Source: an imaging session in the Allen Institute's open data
# When the mouse sits still, a missing image stirs primary visual cortex more than a familiar one

In the primary visual cortex of this mouse, a stream of well-known photographs had two different effects. While the animal moved, each flash excited a small set of neurons and briefly raised the activity of the population. While it sat still, the same flashes held the population below the level it reached in front of an empty grey screen. Leaving out a single flash then doubled its activity.

The doubling looks like a signal of surprise, but the cells behind it suggest a simpler source for much of it. They are neurons that are active on a blank screen, are suppressed by the flashes, and recover whenever the blank lasts long enough. The contrast was easy to see because the mouse gave up its task early, ran hard, and then rested, while the stimulus carried on unchanged.

## The circuit and the hour

The recording follows 478 excitatory cells in a 196-day-old male mouse, though some of the deeper ones may be dendrites. Of these, 400 lie in primary visual cortex (V1): 247 at a depth of 175 µm, in layer 2/3, and 153 at 275 µm, towards the border with layer 4. Another 78 lie at 275 µm in the lateromedial area (LM), a neighbouring area that receives input from V1 and projects back to it. The cells carried the calcium indicator GCaMP6f and were imaged about 11 times a second. "Activity" below means the summed size of detected calcium events, which favours bursts and misses many single spikes. Ranges in brackets are 95% confidence intervals.

One of eight natural images flashed for 0.25 s every 0.75 s, with grey in between. The mouse earned water by licking when the image changed. On 183 occasions a flash was omitted, which stretched the grey gap from 0.5 to 1.25 s. The mouse had seen these images in 39 earlier sessions but had met omissions in only one. Five minutes of grey screen came before and after the hour-long task, and a short natural film was repeated at the end.

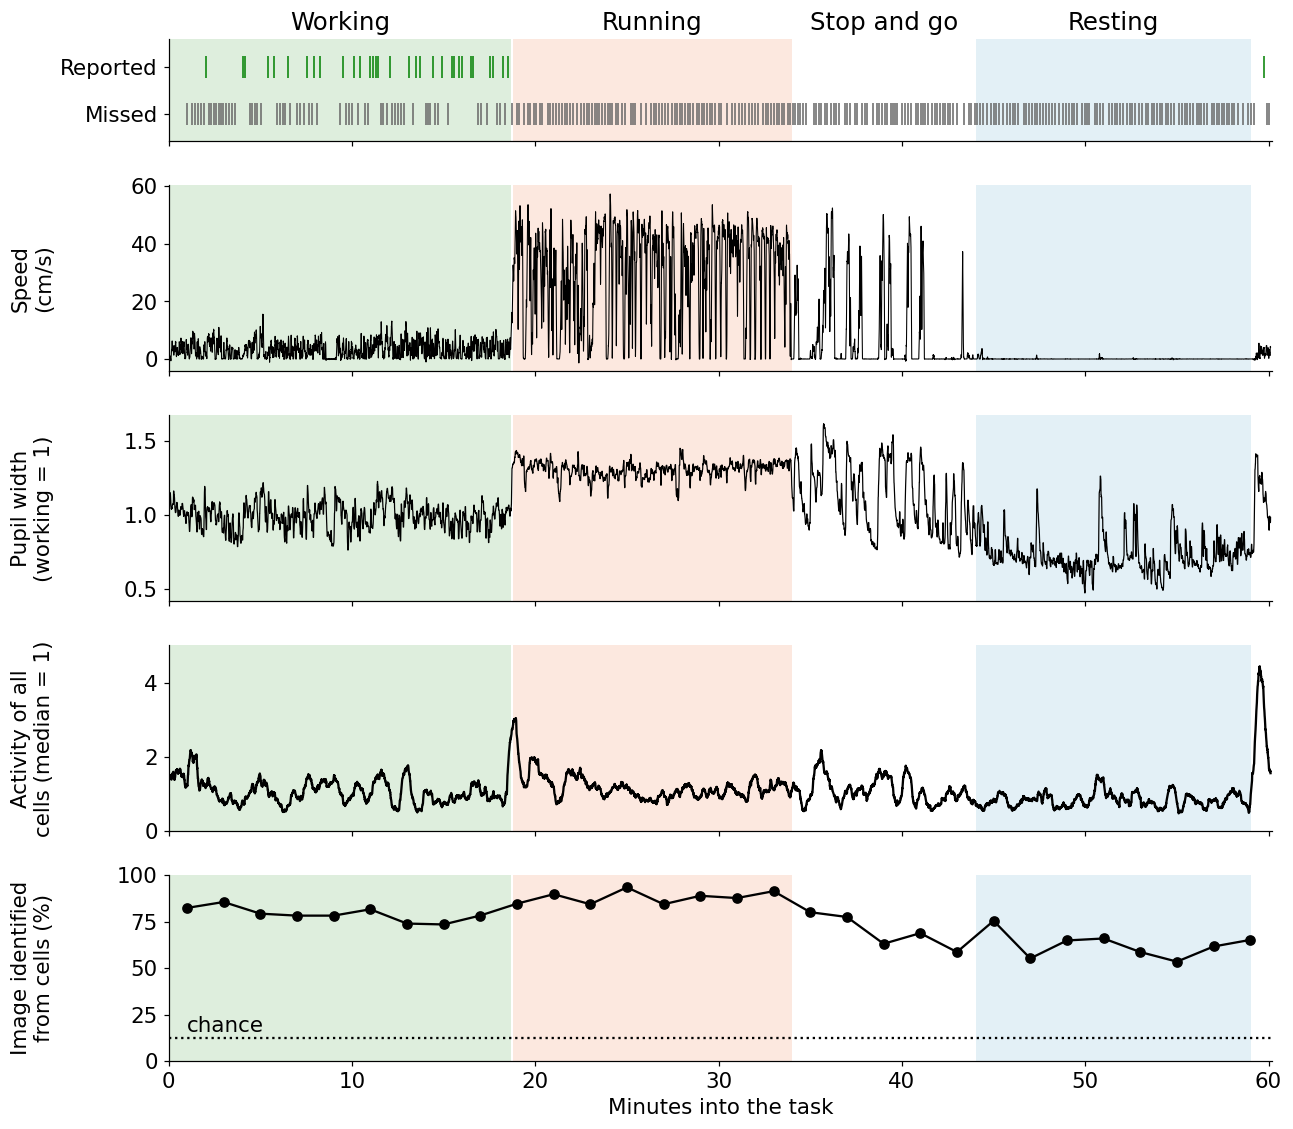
For 19 minutes the mouse worked, modestly. It shuffled at about 3 cm/s, reported 32 of 93 changes and licked on 1 of 13 sham changes. Then it stopped licking and, within seconds, began to run. For 15 minutes it averaged 30 cm/s, with a pupil 31% wider than during work. Ten minutes of stopping and starting followed. It then rested for 15 minutes, with a pupil 30% narrower than during work and the eye opening reduced to about half its area. It reported none of the 235 changes in these three phases, and roused itself only in the last minute.

Each flash can also be classed by what the mouse was doing just before it. "Still" means that the wheel averaged under 1 cm/s over the preceding 1.5 s, and "moving" means anything more.

## 1. Stillness decides what an omission does to V1

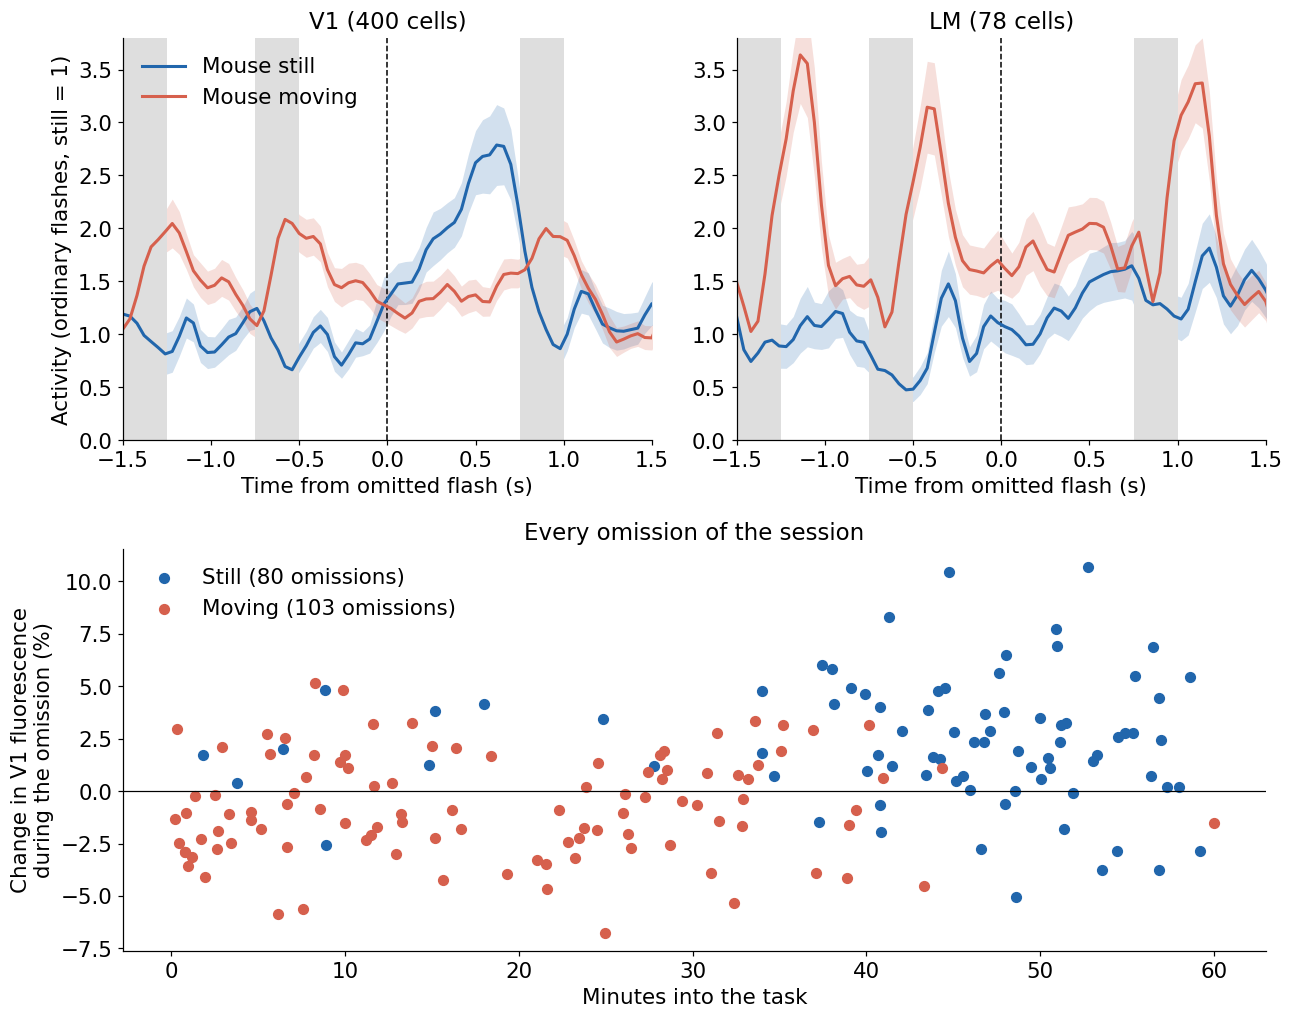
The upper panels show population activity around an omitted flash, with the real flashes as grey bars and standard errors as coloured bands. In the still mouse, V1 activity dipped during each image. When an image failed to come, activity climbed for about 0.6 s and collapsed at the next flash. Over the omitted cycle V1 was 2.1 times as active as over an ordinary one (1.8–2.5), with the same ratio at both depths. In the moving mouse the ratio was 0.88 (0.76–1.01). LM showed much less of the effect, at 1.3 (1.0–1.6) when still and 0.9 when moving.

The rise was common. Mean V1 fluorescence increased on 66 of 80 omissions in the still mouse and on 38 of 103 in the moving mouse. It was unevenly shared: ten cells supplied half of the extra activity, and without them the ratio was 1.6.

Because most of the stillness came late, drowsiness and slow drift in the recording are the obvious rivals. The lower panel argues against both. The 30 omissions that fell in pauses before the resting phase, when the pupil was typically as wide as during work, gave a ratio of 2.3. The difference between still and moving also held within five-minute stretches (p < 0.001). Once stillness was taken into account, pupil width, eye opening and elapsed time explained nothing further. Brain motion was no greater during these omissions than during flashes.

The switch therefore goes with the state of the body, and slow shuffling is enough to throw it. The wheel is only a marker, however. A fast change in neuromodulation that accompanies movement, too quick for the pupil to follow, would look the same.

## 2. One cell in six is released by the gaps

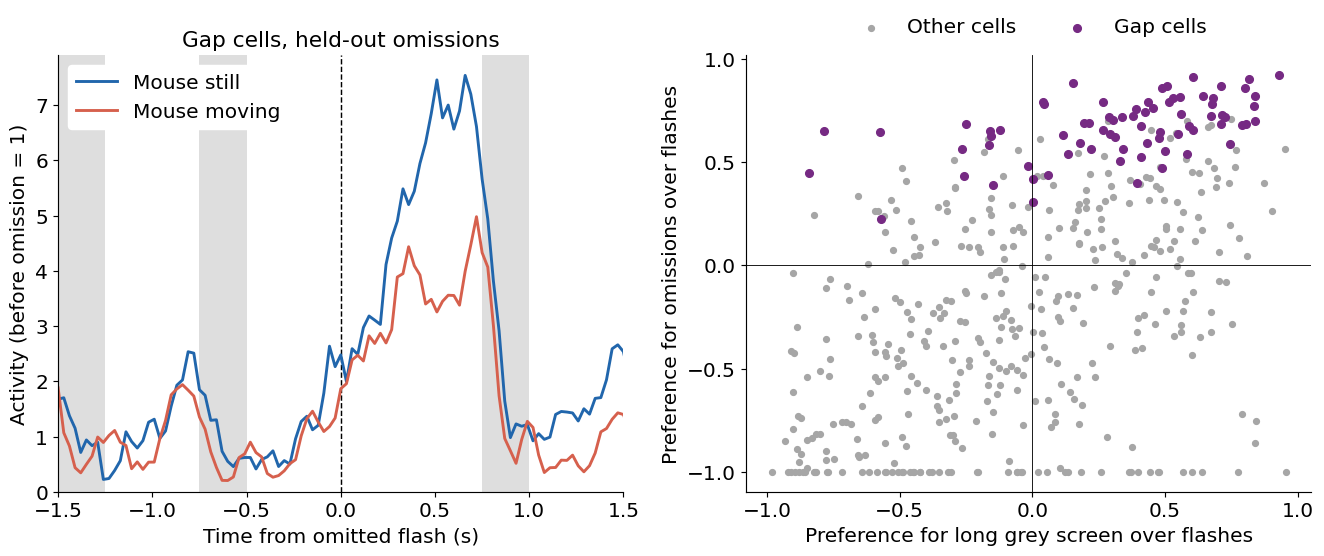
Seventy-five neurons (16%, where about five would pass by chance) were more active during omissions than during flashes. I will call them gap cells. They made up 14% of upper V1, 18% of deeper V1 and 15% of LM. Cells picked out on half of the omissions were four times as active on the other half as during ordinary flashes. Each was an occasional contributor: the median gap cell produced a detectable event on only 6% of omissions.

Their activity does not begin when the image is due. In the ordinary cycle it fell to a minimum about 0.2 s after image onset, then rose 2.5-fold by the end of the gap. An omission let this climb continue, and the next image ended it within about 0.15 s. The left panel shows the same sawtooth before the omission, when nothing unexpected has yet happened. All eight images suppressed the group, but unequally, and 33 gap cells distinguished among them.

Gap cells were released in both states. In V1 their activity rose 5.2-fold during omissions in the still mouse and 3.5-fold in the moving mouse. What changed sign was the rest of the population, which rose 1.5-fold when still but fell to 0.64 when moving, as it lost its image responses. The flat average in the moving mouse thus hides two opposed groups of cells.

The gap cells' signal is their own. In the still mouse, those in V1 brightened by 5.7%, against 1.9% for the surrounding mesh of axons and dendrites. The other cells brightened no more than their surroundings, so their smaller rise is less certain.

Electrode recordings in this task found that visual cortical firing ramps through an omission without a break at the expected time (Nitzan and Buzsáki, 2025, Science Advances). With familiar images, VIP interneurons, which inhibit other inhibitory cells, also ramp between flashes, although such ramps were rare among the excitatory cells of that study (Garrett and colleagues, 2020, eLife). My guess is that each image recruits broad inhibition that takes most of a second to wear off, perhaps hastened by the VIP ramp. No inhibitory cell was recorded here, and a withdrawal of excitation could produce the same shape.

## 3. Gap cells are the cells of the empty screen

If an omission merely lifts suppression, the same cells should be active when there is no flash sequence and nothing to expect. They were. Of the gap cells, 81% were more active during the long grey periods than during flashes, against 39% of the other cells. Across all neurons, preference for omissions tracked preference for the grey screen, with a rank correlation of 0.51 (right panel above; zero means no preference). The relation held for the grey period before the task as well (0.40).

In the still mouse, V1 activity during the flash sequence was only 59% of its grey-screen level, a rough benchmark because activity fell steadily through the first grey period. LM showed no clear suppression, at 114%. During an omission V1 reached about 125% of its grey-screen level, so some three-fifths of the rise was a return to baseline.

The two depths differed. Upper V1 went from 50% to 105%, a simple recovery. Deeper V1 went from 76% to 161%, mostly overshoot. Late in these omissions, V1 gap cells were nearly twice as active as on the grey screen. This excess could be a rebound from inhibition or a true contribution of expectation, and this session cannot tell them apart.

Not every visual input suppressed the resting cortex. During the closing film the mouse was almost motionless and its pupil was as small as during rest. Yet V1 was twice as active as it had been under the flashes, and 156 of the 478 cells followed the film reliably. Familiarity, repetition or the lack of motion in the flashed images could each explain the difference.

Activity on the grey screen bore little trace of the images. Cells that preferred the same image were barely more correlated than other pairs, with at most a faint excess after the task. The overall pattern of correlations matched that of the task only weakly, at 0.07 before and 0.09 after. The match was strongest among close neighbours, which may share light as well as inputs. There is no clear sign that the learned images are rehearsed, though events this sparse could hide weak rehearsal.

## 4. Movement improved the image code, even after the mouse had quit

The images themselves were represented sparsely. In all, 270 cells distinguished among them, 54–57% in each of the three populations, and 159 of these exceeded half of their maximum response for just one image. A typical flash drew a detectable event from about 2% of the cells.

Movement multiplied the response to a cell's preferred image by 2.4 (2.2–2.6). The factor was 3.0 within the stop-and-go phase, and 1.9 within the working phase, where moving meant only shuffling. Preferences largely survived: of 52 cells that were selective during both running and rest, 43 kept the same best image. One exception was that LM responses did not fall during the brief pauses of the running phase.

A linear readout of the population, tested on trials it had not seen, named the image from a single flash 79% of the time during work, 88% during running and 62% during rest. Chance is 12.5%. The narrowed eye does not seem to explain the loss at rest, since accuracy was 61% when the eye was more closed and 63% when it was more open. Within the stop-and-go phase, accuracy was 87% when moving and 59% when still.

Behaviour did not follow the quality of this code. During running the cells identified the new image on 83 of 89 changes, and the mouse reported none. During work they identified it on 54 of 61 misses and 25 of 32 hits. The failures to respond probably arose beyond these areas, in motivation or decision.

Stronger visual responses during locomotion are well known. They are often attributed to disinhibition, although several classes of inhibitory cell also become more active when a mouse runs during visual stimulation (Pakan and colleagues, 2016, eLife). Here the gain accounts for about half of the first finding. Over ordinary flashes V1 was 1.6 times as active when the mouse moved. But during omissions, with no image to amplify, it was 1.6 times as active when the mouse was still (1.2–2.0). Stillness thus went with both weaker image responses and a stronger release in the gap.

## 5. The largest surges marked changes of state

The two most active half-minutes of the task, visible as peaks in the first figure, came when the mouse abandoned licking for running and when it roused from rest. The population reached 2.4 and 3.4 times its usual activity for the images then on screen, against about 2.1 for the next largest peaks. Both V1 depths and LM took part, though ten cells supplied over half of each excess.

Both surges began with an abrupt widening of the pupil, but neither speed nor pupil width alone accounts for them. Sustained running, with an equally wide pupil, held activity at only 1.1 times the usual level. During the larger surge the mouse averaged 2 cm/s and had resumed licking. Cells that preferred the image on screen were amplified no more than the others.

A burst of noradrenaline or acetylcholine at the moment of arousal would fit. That is a guess from two events, both accompanied by eye movements and some brain motion. The second surge does show that the cells were still capable of large signals after an hour of imaging.

## 6. Nearly half of the selective cells peak after the image has gone

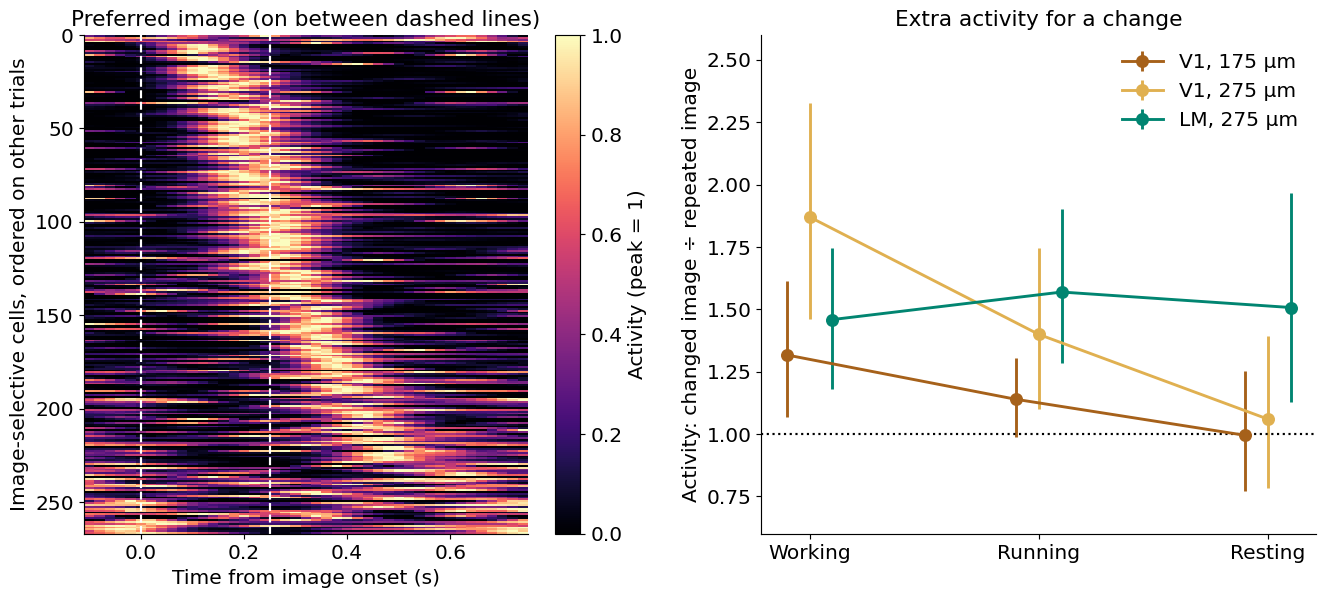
A quarter-second flash set off a sequence about twice as long (left panel). Of the 270 selective cells, 20% peaked within 0.2 s of the onset of their preferred image. Another 47% peaked at 0.3 s or later, when the screen was already grey; these times may run about 0.05 s late. The order was a stable property of the cells, with a rank correlation of 0.58 between separate halves of the trials. Median peak times were 0.28 s at both V1 depths and 0.27 s in LM, but delays of a few tens of milliseconds between areas would be too fine for this recording.

Early and late activity described the image with largely different cells. A readout trained during the flash was 66% correct in that window but only 24% correct shortly after the image ended. A readout trained on the later window reached 52%. Even in the last 0.2 s of the gap, the image could be named 36% of the time.

The late cells may be responding to the disappearance of their image, or rebounding from inhibition specific to it. Since all flashes had the same length, a fixed delay from onset is equally possible. In either case, information about the last image is still present as the next one arrives.

## 7. A changed image evokes extra activity, in V1 most clearly during work

During work, a changed image evoked 1.54 times as much V1 activity as the same image did after four or more repeats (1.28–1.83). The ratio fell to 1.25 during running and to 1.02 at rest (0.81–1.27). In LM it stayed level, at 1.46, 1.57 and 1.51 (right panel above), although LM's responses to both changes and repeats halved at rest. Running therefore improved the description of the image without strengthening V1's emphasis on change.

The extra activity did not track the mouse's decision. During work the V1 ratio was 1.55 on missed changes and 1.34 on detected ones. Adaptation specific to the repeated image is the likeliest source. If so, one skipped flash gives little recovery: preferred responses after an omission were 0.9 to 1.1 times normal in the three populations.

A difference between the areas is not established. Measured as fluorescence, V1's extra response was smallest during running, and in deeper V1 it halved at rest but did not vanish. Three cells supplied over half of LM's extra activity at rest, which was absent from responses to preferred images. The phases also came in a fixed order, so an hour of habituation could mimic an effect of engagement.

## What the session suggests

In this one mouse, familiar flashes acted on V1 in two ways. They excited small, image-specific groups of cells, strongly during movement and weakly during stillness. In both states they also suppressed a group that is active on a blank screen, and this group recovered more strongly in the still mouse. The average response of the area was the balance of the two, and it could reverse during a short pause in walking. An "omission response" in the population average can thus appear or disappear with the animal's movement, with no need for any change in what it expects. Varying the length of the gap while recording inhibitory neurons would show whether anything in that response depends on prediction.

